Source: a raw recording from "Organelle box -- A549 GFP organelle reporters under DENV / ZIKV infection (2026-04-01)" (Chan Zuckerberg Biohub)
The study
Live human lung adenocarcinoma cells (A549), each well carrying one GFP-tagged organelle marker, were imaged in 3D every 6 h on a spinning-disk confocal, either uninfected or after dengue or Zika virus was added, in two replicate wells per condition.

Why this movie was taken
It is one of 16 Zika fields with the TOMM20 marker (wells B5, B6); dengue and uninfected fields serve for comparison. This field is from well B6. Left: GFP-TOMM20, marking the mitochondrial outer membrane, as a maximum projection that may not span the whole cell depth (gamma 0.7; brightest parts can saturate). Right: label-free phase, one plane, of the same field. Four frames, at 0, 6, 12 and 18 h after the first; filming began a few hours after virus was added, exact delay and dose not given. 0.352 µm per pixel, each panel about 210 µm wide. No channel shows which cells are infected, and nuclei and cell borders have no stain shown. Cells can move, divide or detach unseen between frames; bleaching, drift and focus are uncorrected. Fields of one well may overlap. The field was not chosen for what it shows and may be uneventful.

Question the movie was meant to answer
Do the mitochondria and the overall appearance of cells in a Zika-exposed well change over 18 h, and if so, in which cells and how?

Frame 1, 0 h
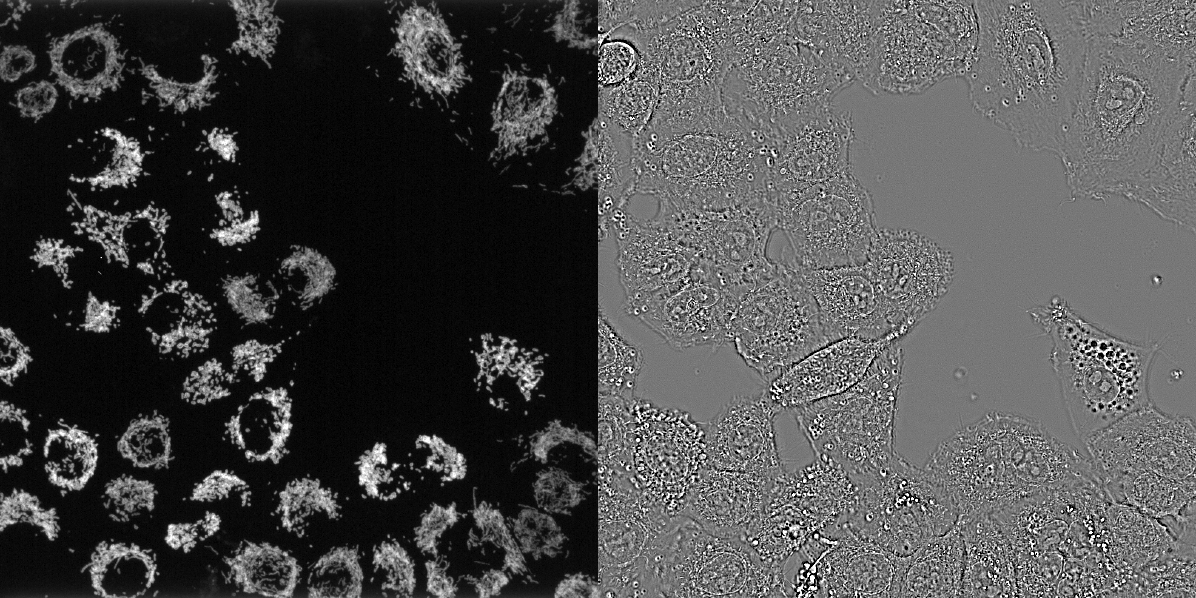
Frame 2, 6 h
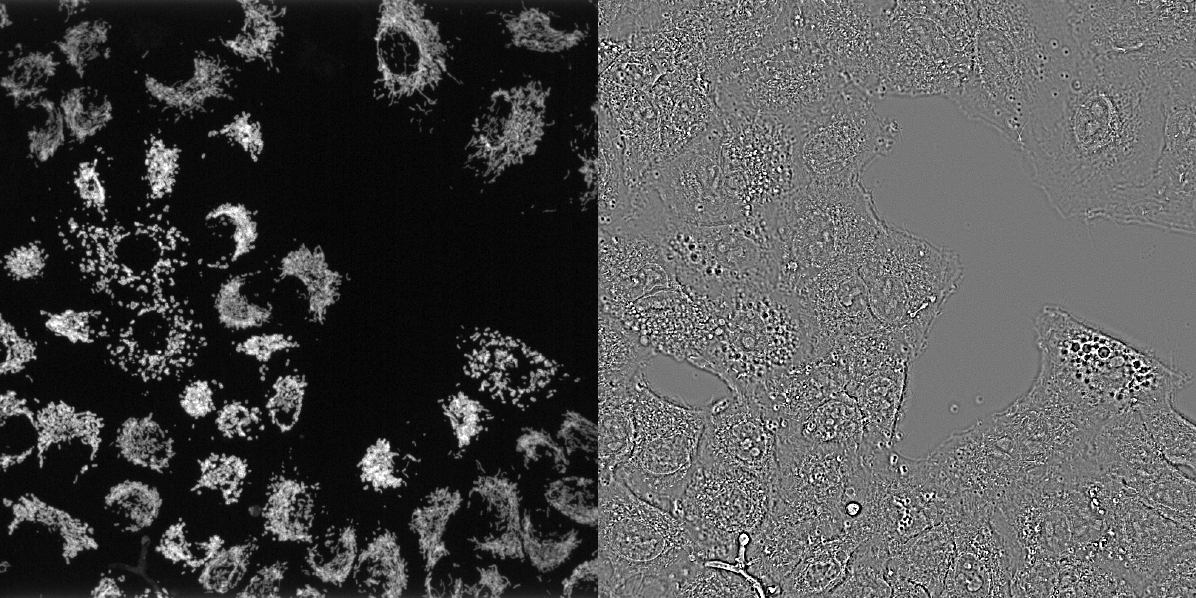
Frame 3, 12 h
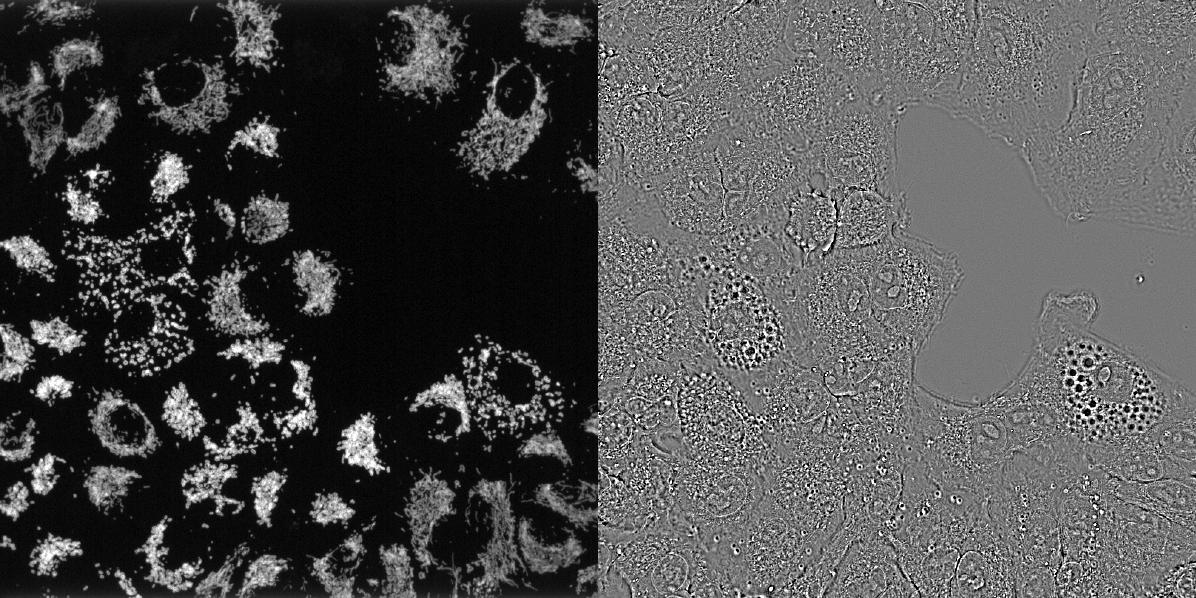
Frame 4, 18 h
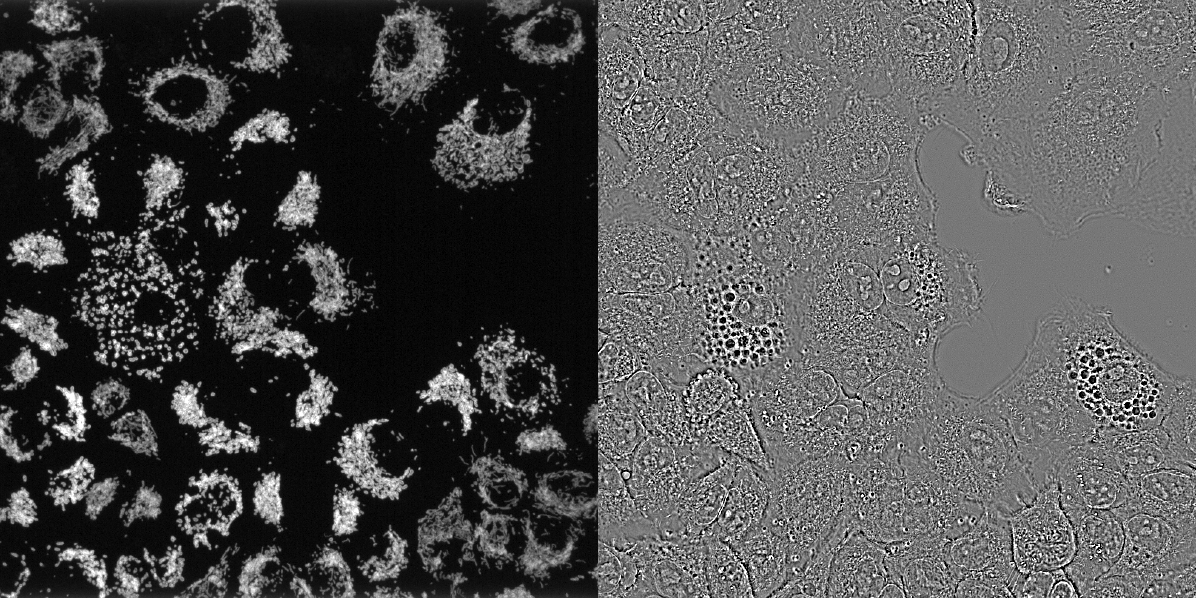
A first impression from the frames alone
Mitochondria fragment and also disperse evenly through the cytoplasm, lastingly, in cells that survive. Seen: at 0 h the lower cell holds a partly clustered mass of short rods. From 6 h both cells carry separate grains and tiny rings spread all around the nucleus, and at 18 h the lower cell's units look fairly uniform in size and spacing, while most neighbours keep compact clusters. Known: fission with perinuclear collapse is a common stress picture, and position is set by microtubule motors and tethers. Inference: two things changed, the fission/fusion balance and the clustering. Simple crowding by inclusions is not enough, because the upper cell is just as scattered at 12 h with only a few inclusions. Lost tethering, a motor shift, or the ER spreading mitochondria apart are candidates. Viral cause is unproven.

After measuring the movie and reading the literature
Mitochondria loosen and scatter in inclusion-filled cells
In 2 neighbouring cells of one Zika-exposed field, and less lastingly in a third, clumped mitochondria loosened into scattered grains over 18 hours, but the pieces did not measurably shorten, those of the two neighbours were not spaced more evenly than chance, and nothing shows whether the virus was the cause.

Infection, fission, tethers and inclusion identity cannot be tested in this film, and the test for fragmentation came out against it. What is seen is narrower than the first reader wrote.

In 2 of 2 named cells, mitochondria go from partly clumped at 0 h to scattered grains and short rods around the nucleus at 6-18 h, while neighbours in the same frames stay compact. The merged pair is the only large territory in this field with fill of 0.70 or less (1 of 10, 1 of 9 and 1 of 10 at 6, 12, 18 h); five other films give 2 of 117 cell-frames, one of them uninfected. Connected masses disappear, mainly in the upper cell (674 to 144 px by 12 h). Yet typical pieces do not shorten: median skeleton length holds or rises and never differs from the cell's own 0 h. A maximum projection joins overlapping mitochondria, so spreading them apart could produce the apparent break-up. I read this as declumping of an already granular population, with fission possible but not shown.

'Evenly' is not supported. The lower cell's spacing lies between two chance models that differ only in the assumed gap, and an even layout of the same shapes would have been detected. The upper cell agrees except in one frame under the looser gap. The third, right-hand cell is somewhat above chance and stays unsettled. Sizes are not uniform, and swelling is not supported by width.

All 3 clearly inclusion-laden cells of the field loosen at some time, but the right cell partly re-clumps by 18 h with its inclusions still present, and 0 of 4 inclusion-bearing cells inspected in other films scatter. GFP is excluded from inclusions in the lower and upper cells, little in the right one. Crowding is not clearly enough, since inclusion-poor parts of the upper cell are equally loose, but phase is one plane, so crowding is not excluded either. The first reader's 'few inclusions' is also doubtful: 54 dark blobs fell in the upper region at 12 h, some of them from the lower cell.

Viral cause cannot be told: no infection marker, and 0 of 2 other Zika fields show it. The record reports no result. The nearest opened paper shows short rods and swollen puncta in Zika-infected neural cells; others show shortening in trophoblasts, dengue-linked fragmentation in A549 and joint droplet-mitochondria dispersal in starvation. What is left as new is a small live example in 2-3 cells. The full 3D stack, with lipid, ER and viral stains, would decide between fission, spreading and crowding.

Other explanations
1. Crowding by inclusions, about 20%. For: GFP exclusion in the lower and upper cells; one phase plane misses inclusions above and below, so 'far' territory may not be far. Against: equal looseness far from visible inclusions; right cell little excluded.
2. True fission of a network, with or without dispersal, about 15%. For: loss of the upper cell's connected mass (674 to 144 px by 12 h). Against: pieces do not shorten. Full 3D stacks and faster imaging would be needed.
3. Spreading, flattening or overlap of cells, so that the projection thins out the same mitochondria, about 15%. For: the measured territory grows (lower 3521 to 9578 px), though the ellipses were drawn larger and the two cells merge by 18 h. Against: most neighbours stay compact.
Separate question, viral cause: cannot tell. For: published Zika work reports short mitochondria and vacuoles. Against: 0 of 2 other Zika fields show it; lower-cell grains and right-cell inclusions were present at 0 h, hours after virus. I put infection of these cells at about 40% (inference only).

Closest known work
Nearest: PMC7785723 (opened, passages): Zika in neural stem cells and SNB-19, short rods and swollen puncta at 24 h, scaling with NS1, with lower MFN2. Same: rods and puncta. Differs: infection stained, other cell types; dispersal and inclusions not mentioned in the passages read.
PMC10539660 (opened, passages): Zika in JEG-3, round and shortened mitochondria from 4 h, NS4A and Drp1. Differs: trophoblasts.
PMC4696832 (opened, passages): dengue in A549, mitofusin cleavage; its protease gives short, fragmented mitochondria. Same cell line, different virus.
PMC6971992 (review, opened, passages): cites Monel 2017 for ER-derived vacuoles and paraptosis-like death with Zika; the original not opened. Differs: these cells are still present at 18 h.
PMC4446796 (opened, passages): starvation disperses lipid droplets and mitochondria together on detyrosinated microtubules. Same: joint dispersal. Differs: no virus.
Left as new: only a live description of declumping without measurable shortening in 2-3 inclusion-laden A549 cells of one Zika-exposed field, cause unknown.

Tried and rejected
Even spacing: the excess seen in a check came from a loose null; a check shows it depends mainly on the assumed gap (1 or 2 px, my choice), not on inclusions, and the even-layout control is detected. This corrects my first version, which credited the inclusions.
Fragmentation: tested by piece length, not supported.
Swelling: suggested by thresholded diameter, not by width. Peak grain brightness is higher than in the rest of the field (lower 0.50-0.66 vs 0.41-0.44), unexplained.
General inclusion-fill relation: main field only.
ZIKV1_6 at 18 h had one tile with fill 0.52 and 7 blobs; inspected, it is ring-shaped small cells around nuclei, not scattered grains. The ZIKV1_6 territory at 0.70 (12 h, x 263, y 308) was not cropped separately.
Folder other4 was unopened by me and of unknown identity; it entered a check by mistake and is excluded from counts.
Limits: hand-drawn ellipses that include parts of the adjoining cell (upper 12 h overlaps the lower), 3 cells, no neighbour-by-neighbour classification, and the uninfected2_2 6 h frame is out of focus.

